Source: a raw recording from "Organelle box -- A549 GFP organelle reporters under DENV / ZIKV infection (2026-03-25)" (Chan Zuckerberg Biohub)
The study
Live A549 human lung adenocarcinoma cells, each well carrying one GFP-tagged organelle marker, were imaged in 3D every 6 h on a spinning-disk confocal under dengue infection, Zika infection or no infection (two control wells).

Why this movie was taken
It is one of 9 fields from the dengue well (C1) with this marker, part of a systematic collection for comparing organelles across conditions; it was not chosen for what it shows. Left panel: GFP-tagged NPM1, a nucleolus marker, as a maximum projection that may not span the whole cell depth, shown with gamma 0.7; the brightest parts can saturate. Right panel: label-free phase of the same field, one plane, reconstructed from brightfield. 0.353 µm per pixel. Only 4 frames, at 0, 6, 12 and 18 h after the first; filming began a few hours after virus was added (exact time and dose not given). No channel reports which cells are infected. Cells can move, divide or detach unseen between frames. Bleaching, drift and focus are uncorrected. Fields of one well may overlap and are not independent replicates.

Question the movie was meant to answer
Do the NPM1 signal, the nuclei, or the number and appearance of the cells change over 18 h in a dengue-infected well, and if so, how does this compare with uninfected and Zika wells?

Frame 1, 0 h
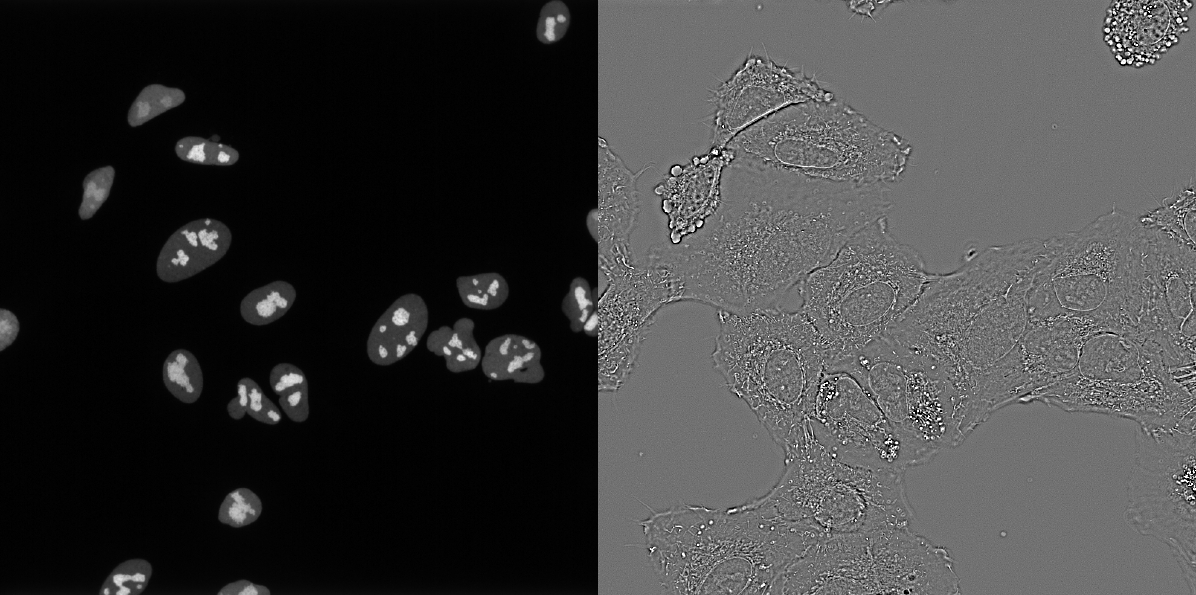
These A549 lung cells are in interphase and most are assembling ribosomes, as far as their nucleoli show. NPM1 is a mobile chaperone that helps form the nucleolus's outer granular component, where pre-ribosomal particles mature. It concentrates there by phase separation and exchanges with a dilute nucleoplasmic pool. Both pools are visible: bright, lobed nucleoli, one to several per nucleus, sit in a dimmer nucleoplasm. The irregular nucleolar outlines fit active rRNA synthesis; in other work, blocking RNA polymerase I segregates nucleoli or releases NPM1 (PMC6551681).

Dengue replicates its RNA on ER membranes, but its capsid and NS5 proteins can enter the nucleus (PMC11926096). The experiment therefore asks whether infection, directly or through stress, disturbs this compartment. Virus was added hours ago, so this is not a pre-infection baseline, and no cell can be called infected.

Most cells are spread and in contact, and none shows mitotic chromosomes; one round nucleus cut by the field edge has blurred nucleoli and could be nearing division. Some cells are already unusual. A shrunken, blebbing cell and a spread neighbour at the upper edge of the group divide their NPM1 differently: the nucleoplasm is about 1.5 times brighter than in most nuclei and the nucleoli about 40% dimmer, while average nuclear signal is ordinary. That is weaker nucleolar retention rather than low expression, and uninfected wells contain such cells too. Another rounded cell covered in blebs or vesicles keeps distinct nucleoli. Several nuclei are lobed or budded, possibly from earlier faulty divisions in this aneuploid line, and two neighbouring cells hold dense granule clusters.

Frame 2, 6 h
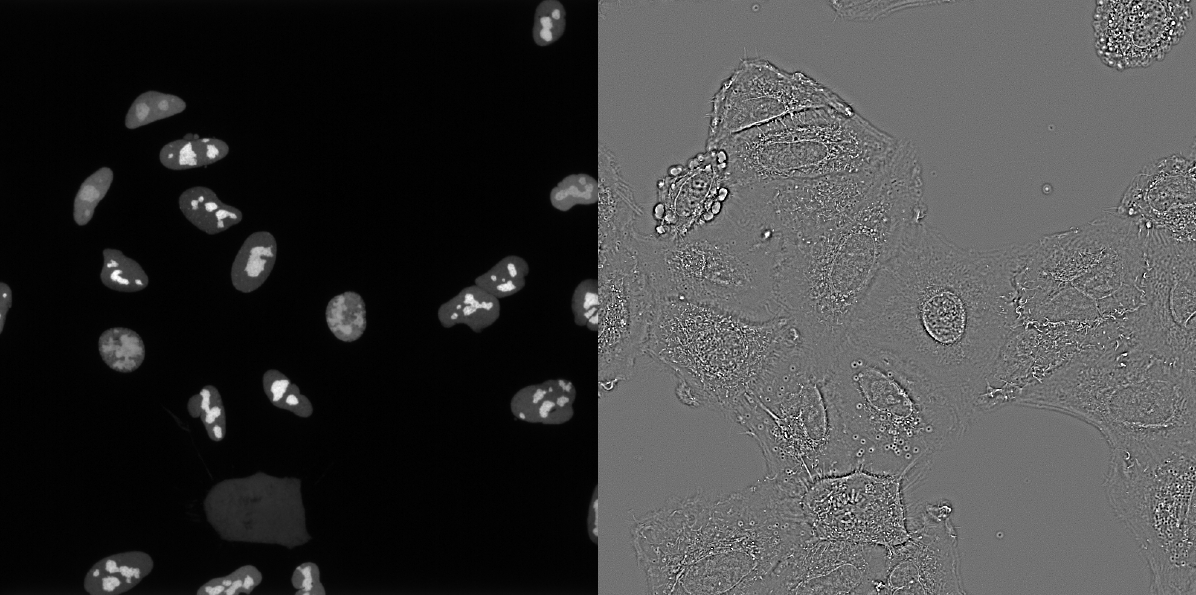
These cells are still cycling in the dengue well. The lower cell with a single nucleolus at 0 h is probably the one now in mitosis. With the nuclear envelope gone, NPM1 fills its contracted body, leaving a faint dark central patch that is probably chromosomes, and thin retraction fibres hold it to the substrate. In other work, CDK1 shuts down rRNA transcription and phosphorylates NPM1, dissolving the nucleolus.

Two other nuclei have rounded while their cells stay spread. Their NPM1 forms a dim mesh with blurred borders and has partly moved outward: the nucleoplasm is about 1.5 times brighter than in the nuclei there before, and the nucleoli about 30% dimmer. Prophase disassembly is the likeliest reading, because one of them also looks coarsely granular in phase, as condensing chromatin would, and in other work NPM1 leaves nucleolar chromatin in earliest prophase without nucleolar stress (PMC8823707). Early G1 reassembly or stress-induced NPM1 release remain possible.

The largest nucleus, below the upper group, has probably divided unseen, since two smaller nuclei with similar nucleoli now flank its former position. Elsewhere nucleoli remain bright and lobed, and a budded nucleus keeps its bud. The blebbing cell persists, its NPM1 still weakly concentrated. None of this shows a dengue effect.

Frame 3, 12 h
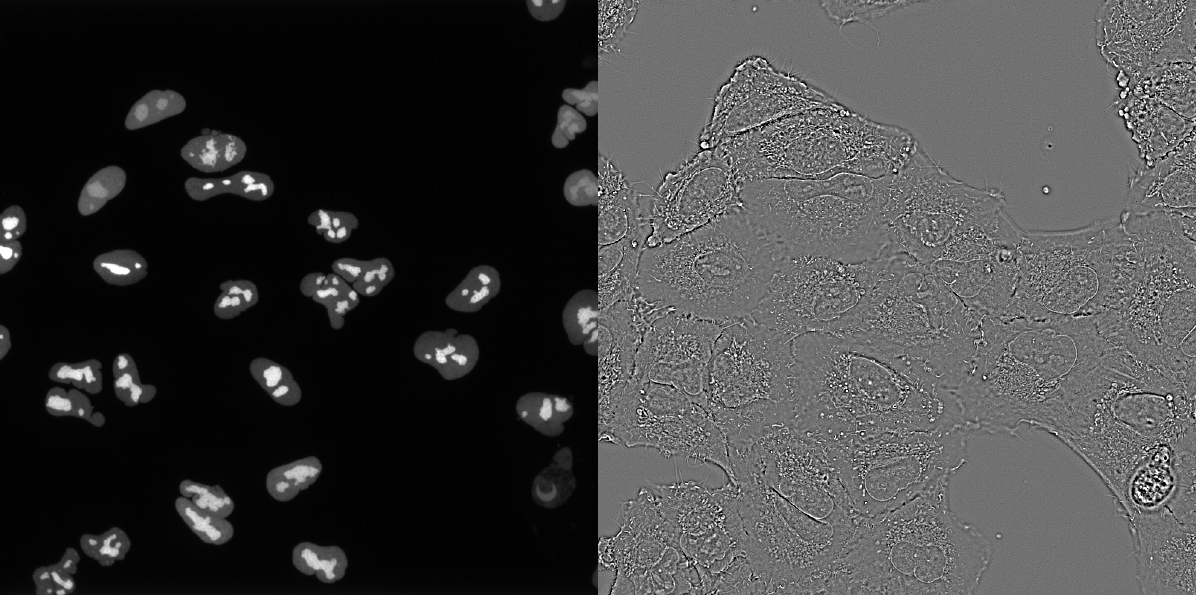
Division dominates this interval: nuclei rise from about 22 to 31, though several at the edges may have migrated in. All three cells that looked mitotic or near mitosis have apparently divided and rebuilt their nucleoli. Each rounded nucleus with meshed NPM1 is replaced by a neighbouring pair, and the contracted cell probably by two closely apposed nuclei, although another nucleus nearby leaves that parentage less certain. The paired outcomes make prophase the best reading at 6 h and weaken stress-induced release. NPM1 is again concentrated in bright, irregular nucleoli, as expected when falling CDK1 activity lets rRNA synthesis and granular-component assembly resume. The large lower-left nucleus has probably divided unseen as well, since two smaller, lobed nuclei now lie there. Several of the new nuclei are lobed or budded, possibly from uneven chromosome segregation or nuclear reassembly, but lobed nuclei are also common in uninfected wells.

The blebbing cell has flattened and respread, its nucleus about 15% larger in outline, so it was not irreversibly dying as its earlier appearance might have implied; its weak nucleolar contrast persists. The separate rounded, bleb-covered cell has also smoothed and spread.

At the right, a small, rounded, granular cell holds dim NPM1 with a brighter crescent, probably a dying cell with a collapsing nucleus. Its cause is unknown. Overall, proliferation continues, without a visible field-wide nucleolar response to dengue.

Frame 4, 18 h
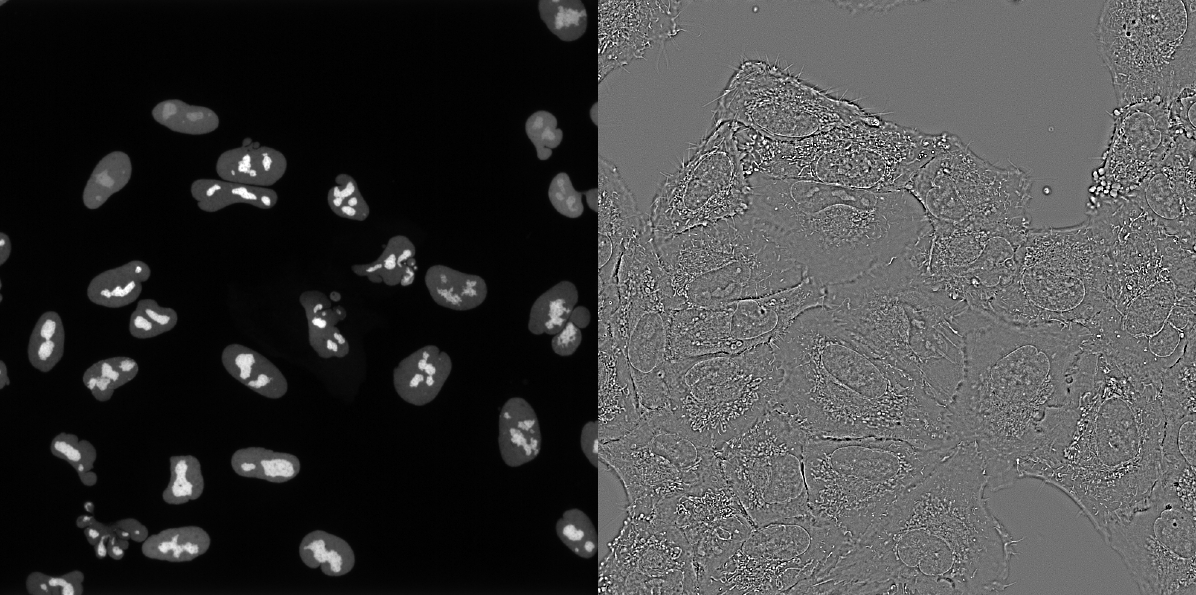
Most cells are still maintaining ribosome-building nucleoli: NPM1 stays in bright, irregular bodies, and no cell is in mitosis now. The closely apposed lower daughters appear to have moved apart, and several nuclei look larger, consistent with interphase growth. One right-hand nucleus has paler, ragged nucleoli, but its nucleoplasm is not brighter, so NPM1 release is not shown.

Nuclear shape is the clearer problem. At the lower left, one nucleus is split into many lobes and fragments, several still concentrating NPM1, while the cell looks spread in phase. A small, lobed but intact nucleus lay there 6 h ago, probably a recent daughter. A second mitosis so soon is unlikely, so it more likely broke up in interphase, perhaps along defects left by the earlier division; early death remains possible. The two nuclei at the site of the central daughter pair, lobed but without visible detached pieces at 12 h, now both have micronuclei or small fragments. In other cells, nuclear budding can make micronuclei during interphase (PMC3206950). One of this pair also shows a faint NPM1 haze in its cytoplasm and a relatively dim nucleoplasm. The haze was absent at 12 h, which fits later nuclear envelope leakage better than incomplete re-import after division. Another nucleus has gained a bud holding a small nucleolus.

The probable dying cell has gone, presumably detached or cleared. The two upper nuclei keep weak nucleolar contrast.

These defects are scattered. Uninfected wells also contain lobed and fragmented nuclei and cells with cytoplasmic NPM1, so infection need not explain them.

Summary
Nucleoli are condensates that assemble ribosomes. NPM1 builds their granular component while rRNA is made and disperses when mitosis stops synthesis. At 0 h nearly all cells were in interphase, with NPM1 in bright, irregular nucleoli. At 6 h one contracted mitotic cell had NPM1 throughout its body, and two rounded nuclei held it in a dim mesh with a brighter nucleoplasm, probably in prophase. By 12 h nuclear pairs with rebuilt nucleoli occupied these sites, so NPM1 dispersal was apparently reversible and tied to division. At 18 h no cell was mitotic and most nucleoli were still prominent.

The cell sheet filled in, and nuclei, including those cut by the edges, rose from roughly 19 to 22, 31 and 32, through division and perhaps migration. Two blebbing cells respread between 6 and 12 h, and one probable dying cell was present at 12 h and gone by 18 h. Lobed and budded nuclei were present throughout; the most fragmented appeared at 18 h, at sites where lobed nuclei, probably recent daughters, had lain at 12 h.

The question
The movie answers this partly. Within this field, NPM1 localization changes mainly with apparent mitosis (6 to 12 h), and most interphase nucleoli look similar at 0 and 18 h. Nuclei become more numerous, especially between 6 and 12 h, and cell cover increases; widespread death is not seen.

Five other fields (three uninfected, one Zika, one more dengue) show no clear difference. Nuclear regions, with touching nuclei merged, rose 1.5-fold here and in the other dengue field, 1.6-fold in Zika, and 1.3- to 2.3-fold in uninfected fields. The median nucleolus-to-nucleoplasm ratio was 5.1 to 6.6 here, 5.3 to 8.1 in uninfected fields and 5.4 to 6.4 in Zika. Irregular outlines, a crude score inflated by touching nuclei, made up 10 to 35% here and 21 to 48% in uninfected fields. Weak nucleolar contrast, fragmented nuclei and cytoplasmic NPM1 all occur without virus. This is a comparison of a few fields and wells. Infection may be sparse or early, so it does not show that dengue spares nucleoli. Subtle changes would need unsaturated, bleaching-corrected measurements in cells known to be infected.

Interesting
1. Buds and fragments often contain nucleoli, and one micronucleated cell at 18 h has a cytoplasmic NPM1 haze that was absent around the same site at 12 h. Nuclei misshapen by division may go on to fragment and leak in interphase; faulty mitosis leaving rDNA chromosomes in separate pieces may be the origin. The abnormal shapes are clear, their causes uncertain, and uninfected wells have similar cells. Faster imaging with H2B, rDNA FISH and lamin or cGAS staining would test this, with defects scored in all wells.

2. Two upper nuclei keep weak nucleolar contrast for 18 h, with some smooth, rounded nucleoli; several right-edge nuclei look similar, the first already by 6 h. Their nucleoplasm is about 1.5 times brighter than most and their nucleoli dimmer, with ordinary average signal, so NPM1 is distributed differently rather than scarce. Such nuclei also occur in uninfected wells, especially one field, so infection is not required (fairly confident in the pattern, low in cause). A stable cell state, reduced rRNA synthesis or stress is possible. EU labelling, endogenous NPM1 and dengue NS3 or dsRNA staining would separate these.

3. Two blebbing cells apparently recovered by 12 h, one with weak nucleolar contrast and one with strong, so blebbing may reflect reversible contractility or failed attachment rather than death (fairly confident). Frequent imaging with caspase and membrane-integrity reporters, with and without ROCK inhibition, would test it.

